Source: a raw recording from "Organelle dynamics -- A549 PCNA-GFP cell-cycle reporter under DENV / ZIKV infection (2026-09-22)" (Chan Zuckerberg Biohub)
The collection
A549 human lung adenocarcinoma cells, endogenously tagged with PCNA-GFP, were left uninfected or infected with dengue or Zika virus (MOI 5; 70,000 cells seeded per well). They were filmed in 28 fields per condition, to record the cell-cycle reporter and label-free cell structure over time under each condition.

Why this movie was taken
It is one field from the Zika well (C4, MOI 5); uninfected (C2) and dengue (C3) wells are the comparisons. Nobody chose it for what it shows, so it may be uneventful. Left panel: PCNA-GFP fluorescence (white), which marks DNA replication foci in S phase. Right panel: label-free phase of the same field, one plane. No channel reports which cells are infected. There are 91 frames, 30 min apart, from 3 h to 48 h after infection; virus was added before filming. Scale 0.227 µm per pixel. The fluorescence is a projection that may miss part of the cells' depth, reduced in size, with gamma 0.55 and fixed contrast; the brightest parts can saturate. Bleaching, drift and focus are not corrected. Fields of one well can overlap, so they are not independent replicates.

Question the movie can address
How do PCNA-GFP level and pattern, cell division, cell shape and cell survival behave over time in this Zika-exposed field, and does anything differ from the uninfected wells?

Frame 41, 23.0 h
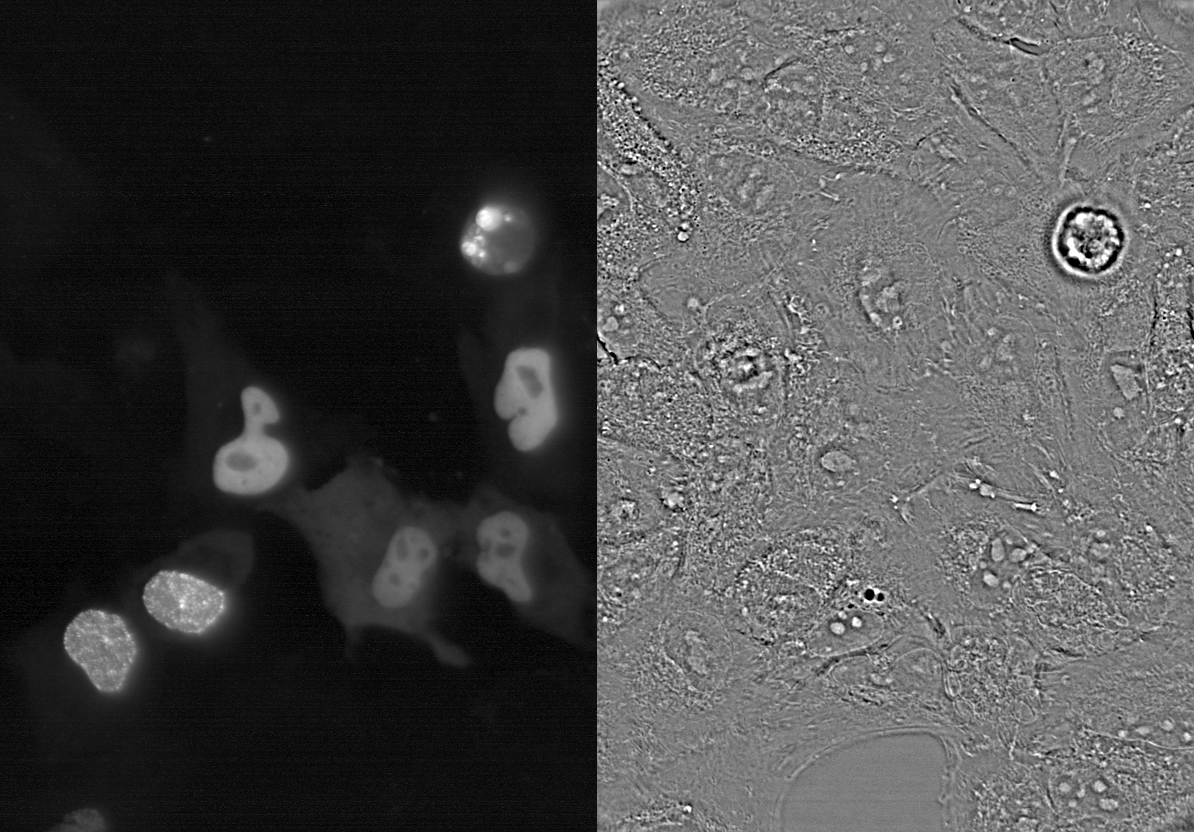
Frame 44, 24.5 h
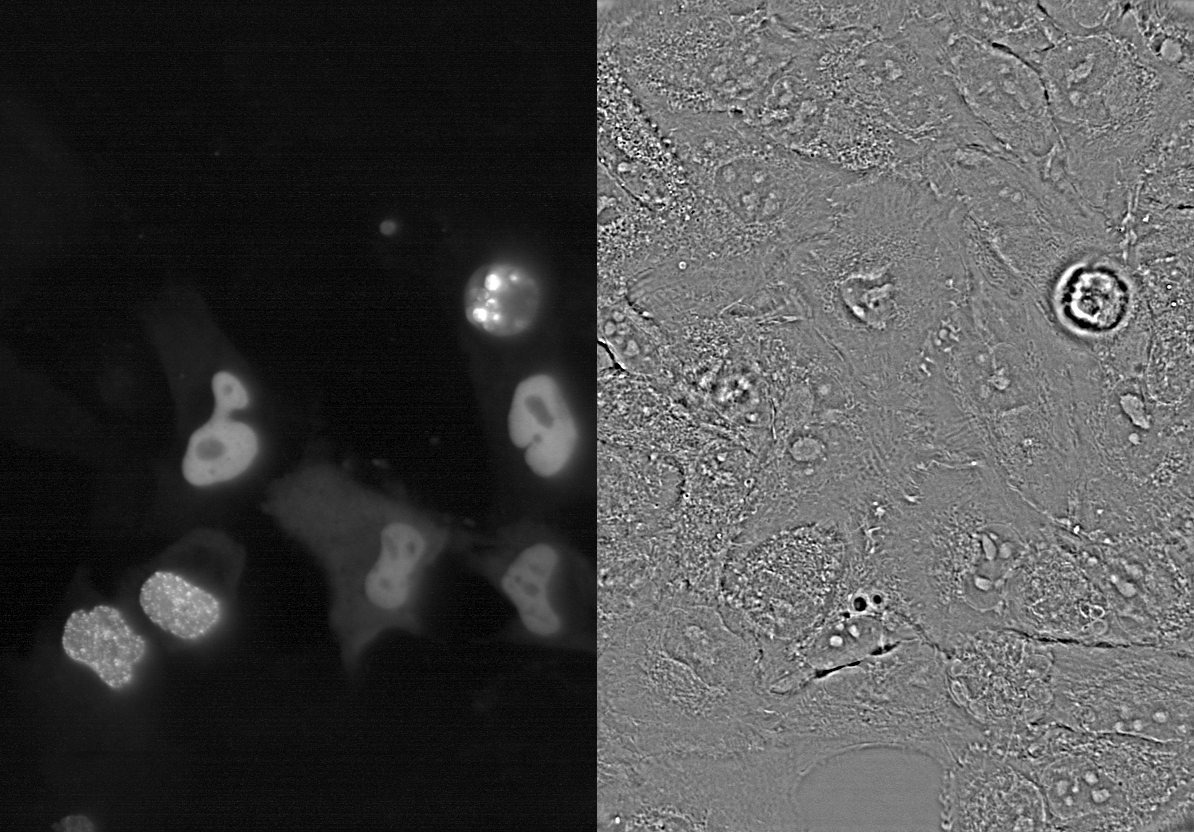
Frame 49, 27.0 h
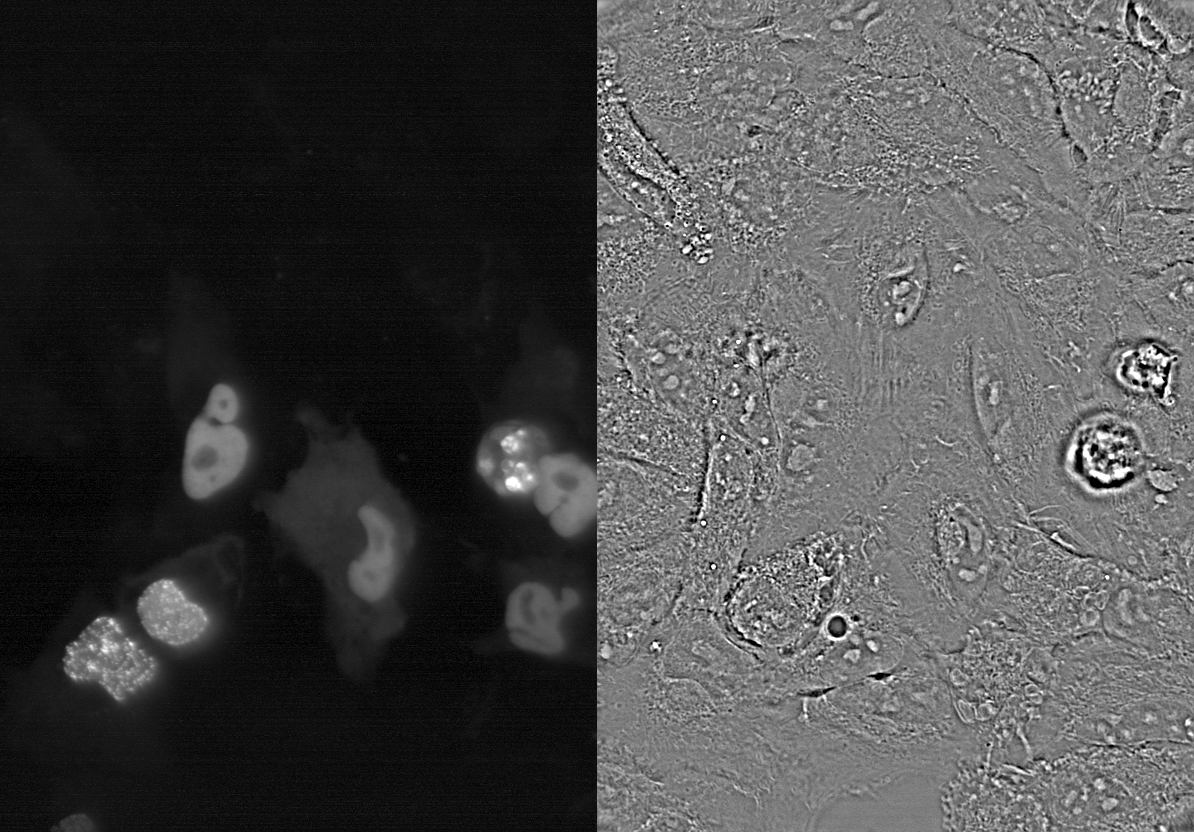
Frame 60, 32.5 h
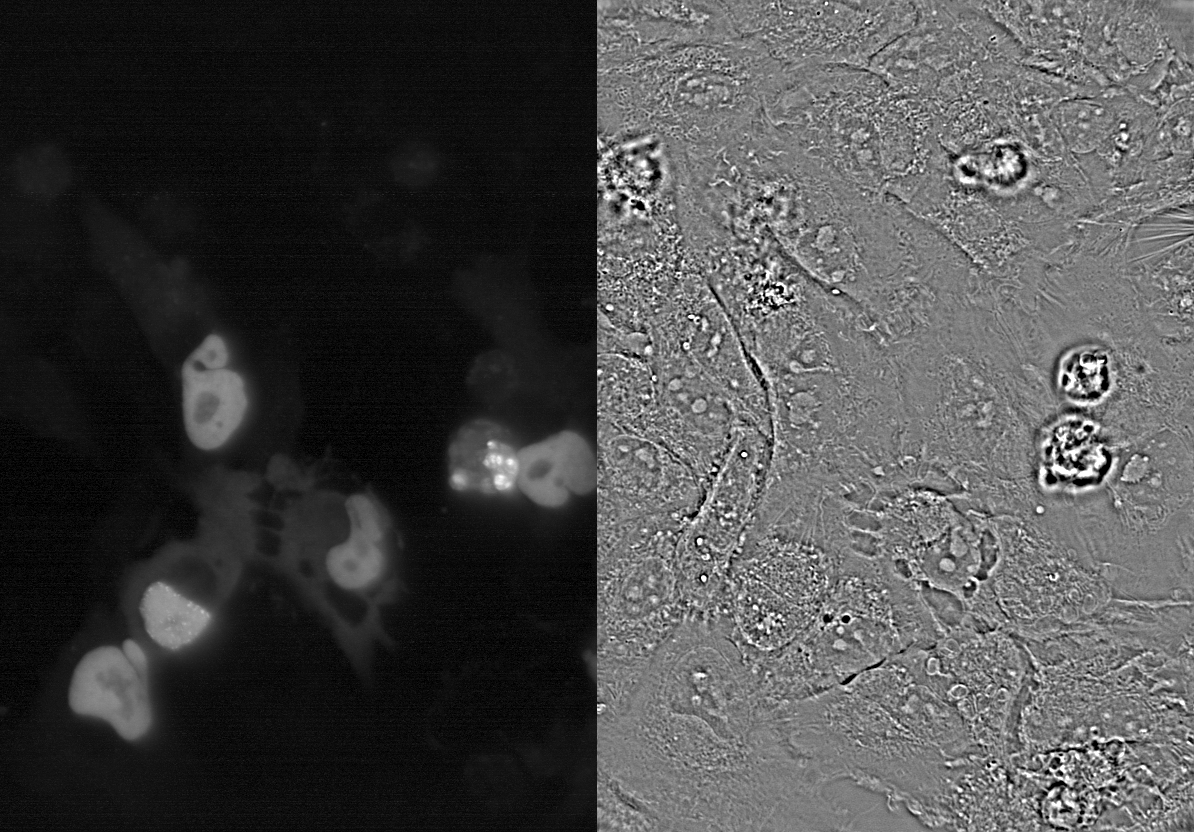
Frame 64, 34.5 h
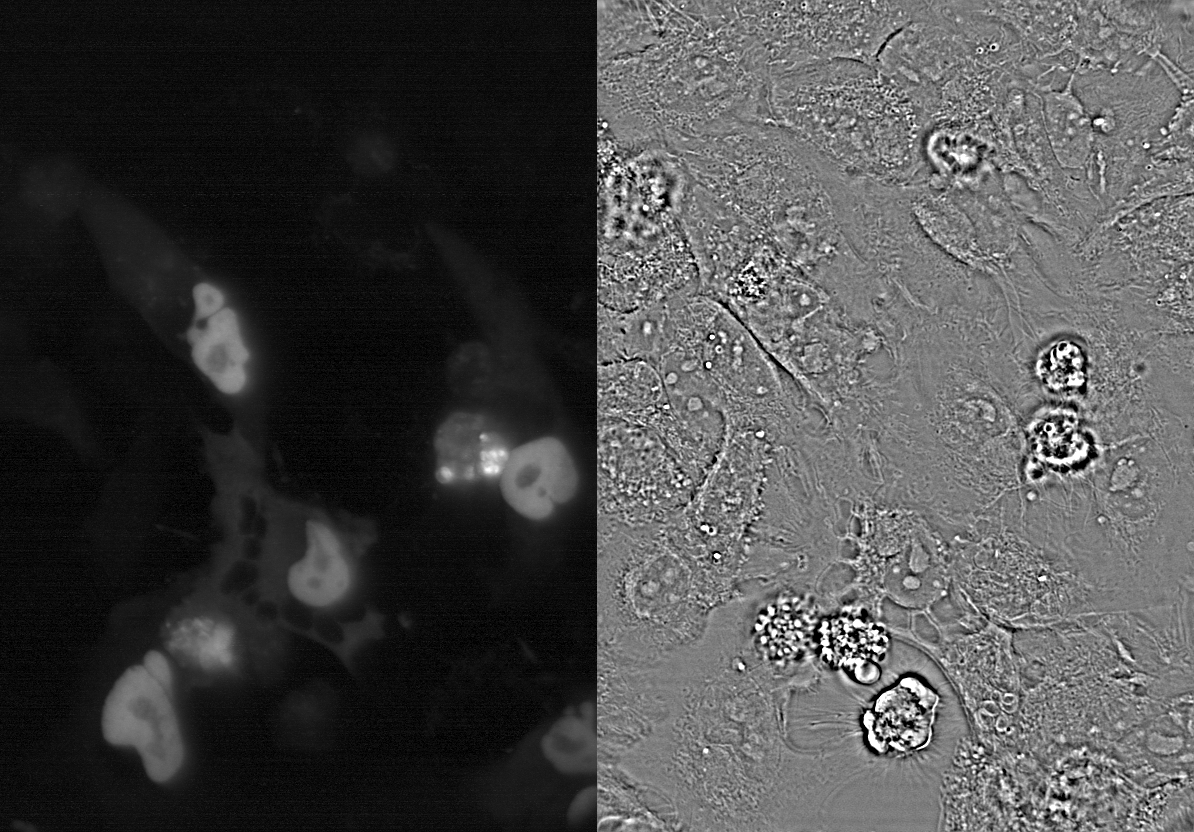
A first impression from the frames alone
The PCNA-poor body may be a whole engulfed cell (cell-in-cell), not only a viral factory. Seen: from about 24.5 h a thin shell of PCNA-containing cytoplasm encloses a nearly nucleus-sized zone that excludes GFP, and the host nucleus is pressed flat against it. At 28.5 and 30 h phase shows a rounded granular body there, bordered on one side by a sharp clear crescent. Known: in entosis or engulfment an inner cell sits in a vacuole, often with a crescent cleft, and bends the host nucleus; Zika replication membranes also gather on one side of the nucleus and can bend it. Inference: the sharp border and cleft fit a vacuole around an object better than a plain ER cluster. By 34.5 h an unlabelled granular round body lies against the dying host; whether it is a neighbour or a released inner cell is unresolved. Most neighbours lack GFP, so an engulfed one would look like a hole in the host's signal.

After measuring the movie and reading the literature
Hole beside nucleus: probably not a swallowed cell
In one Zika-exposed cell a dim, grainy zone slowly forms beside the nucleus and flattens it; the clear crescent that looked like the edge of a swallowed cell lies around both the nucleus and the zone, and the adjacent neighbour stays outside, so a known kind of one-sided viral compartment fits better, although no marker was present to prove it.

The finding asked whether a dim body beside a replicating nucleus in a Zika-exposed A549 cell might be a swallowed neighbour. The two decisive tests, a z-stack and a membrane or viral label, could not be run, and the control comparison failed its positive control. What follows rests on one cell.

A granular zone of about 55-86 µm2 lies against the right nucleus of the pair, with GFP at 0.55-0.70 of the surrounding cytoplasm. It is faintly present at 17.5-20 h and gains contrast slowly. The nuclear outline shrinks from about 190 to about 145 µm2 and is flat on the facing side, although solidity changes little. Nuclear GFP is stable, so bleaching does not explain it.

The sharp crescent that suggested an entotic vacuole is a different structure. It opens at 26-27 h, is wide at 27.5-30 h and has closed by 32 h in both channels. In 4 of 4 overlaid frames the 'rounded body' inside the crescent is the host's own nucleus together with the zone (registration). In entosis the cleft surrounds the inner cell and the host nucleus is pressed outside it. No second nucleus appears in the zone, in one phase plane.

The adjacent unlabelled neighbour, recognisable by bright nucleoli, is outside the host in the sampled frames from about 11 h to 33.5 h, then rounds and blebs in place. It accounts for the round body at 34.5 h. Other neighbours were not each tracked.

The best explanation, about 70%, is a one-sided cluster of replication membranes. Zika builds perinuclear compartments of 50-300 µm2 in HeLa, rising from 16 h, and in A549 these cluster on one side of the nucleus, with a microtubule cage around cluster and nucleus. That cage could make nucleus and zone behave as one unit, but this is inference; so is infection of this cell. The clefts are probably peripheral fluid vacuoles.

One further cell in another Zika field shows a similar zone. Against specificity, uninfected fields also contain GFP dips and lobed nuclei, and the detector missed the main case.

Projection could turn an overlying or underlying body into a partial GFP dip, and one phase plane could hide a nucleus; neither is excluded. It would not by itself make a cleft that appears and closes together in both channels.

The record has no paper. The compartment is already known (nearest: PMC13288479); only the transient cleft in one cell is unexplained.

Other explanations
Non-viral juxtanuclear organelle cluster (Golgi/centrosome, stress aggresome), about 16%. For: soluble GFP is dimmer among membranes in any cell; dips occur in uninfected fields. Against: size, persistence and flattened nucleus; no equally clear case in the uninfected frames viewed.
Unlabelled neighbour lying above or below, about 7%. For: the GFP is a projection with only partial dimming; phase is one plane. Against: the zone stays with the nucleus for over 12 h, and no outline of such a cell is seen.
Engulfed unlabelled cell in the zone, about 4%. For: flattened host nucleus, GFP-poor hole, sharp cleft. Against: the cleft encloses the host nucleus too (4 of 4 overlays), no second nucleus, gradual onset, adjacent neighbour outside until it dies. Not excluded: other neighbours were not each tracked, and the z-stack was not available.
Reverse cell-in-cell (the nucleus-and-zone unit inside a GFP+ neighbour), about 3%. For: the cleft nearly encircles the unit and the shell is GFP+. Against: the shell is continuous with the same cell's cytoplasm before the cleft opens (frames 44-48); the cleft closes without exit; no second nucleus in the shell.
Bleaching, drift or display artefact: rejected; nuclear GFP stays at 330-377 and structures persist over many frames in both panels.

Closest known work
Nearest: PMC13288479 (opened, passages): ZIKV and WNV in A549; replication vesicles cluster on one side of the nucleus at the MTOC, in a vimentin cage, with a microtubule cage around both cluster and nucleus. Same: cell line, virus, one-sided zone, a boundary around nucleus plus cluster. Differs: fixed and stained; no PCNA-GFP dimming or phase cleft in the passages read. Left as new: only the live sequence in 1 cell of a dimming zone followed by a transient cleft around nucleus plus zone.
PMC10754076 (opened): live ZIKV perinuclear main replication compartments in HeLa, 50-300 µm2, rising from 16 h. Same size and timing. Differs: ER-marker positive, other cell line.
PMC5915449 (opened, passages): ZIKV perinuclear factories in Vero cells from 12 h.
PMC13517270 (opened, passages): toroidal ZIKV compartment adjacent to the nucleus; NS3 sufficient for a similar structure.
PMC9640912 (opened, passages): live DENV-linked perinuclear ER signal increase in U2OS.
PMC7563411 (opened, passages): entosis criteria (crescent host nucleus, inner cell in a wide vacuole). Differs: here the cleft encloses the host nucleus and no inner nucleus is seen.
PMC9555206 (search abstract only): ZIKV-induced vacuoles as a paraptosis signature in neural progenitors; a lead for the clefts.

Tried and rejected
The first dip detector missed the target between frames 44 and 61; its late-dip counts were higher in the uninfected fields (12 and 5) than in the main movie or C_4_0139 (1 each), with 10 in C_4_0031 and 3 in dengue, which goes against a Zika-specific reading, though many are not verified zones. A second version returned no output. The third found three tracks, all in C_4_0031, but none for the target. The segmentation in a check merges zone, cleft and outside background in several frames; only components clearly in the zone are quoted. The C_4_0031 track at (363,150) was not counted. Searches for cell-in-cell with Zika, dengue or A549 returned no report of entosis in flavivirus-infected A549 cells. Not run: z-stack inspection (not available), tracking of every neighbour, markers, the remaining three listed movies.

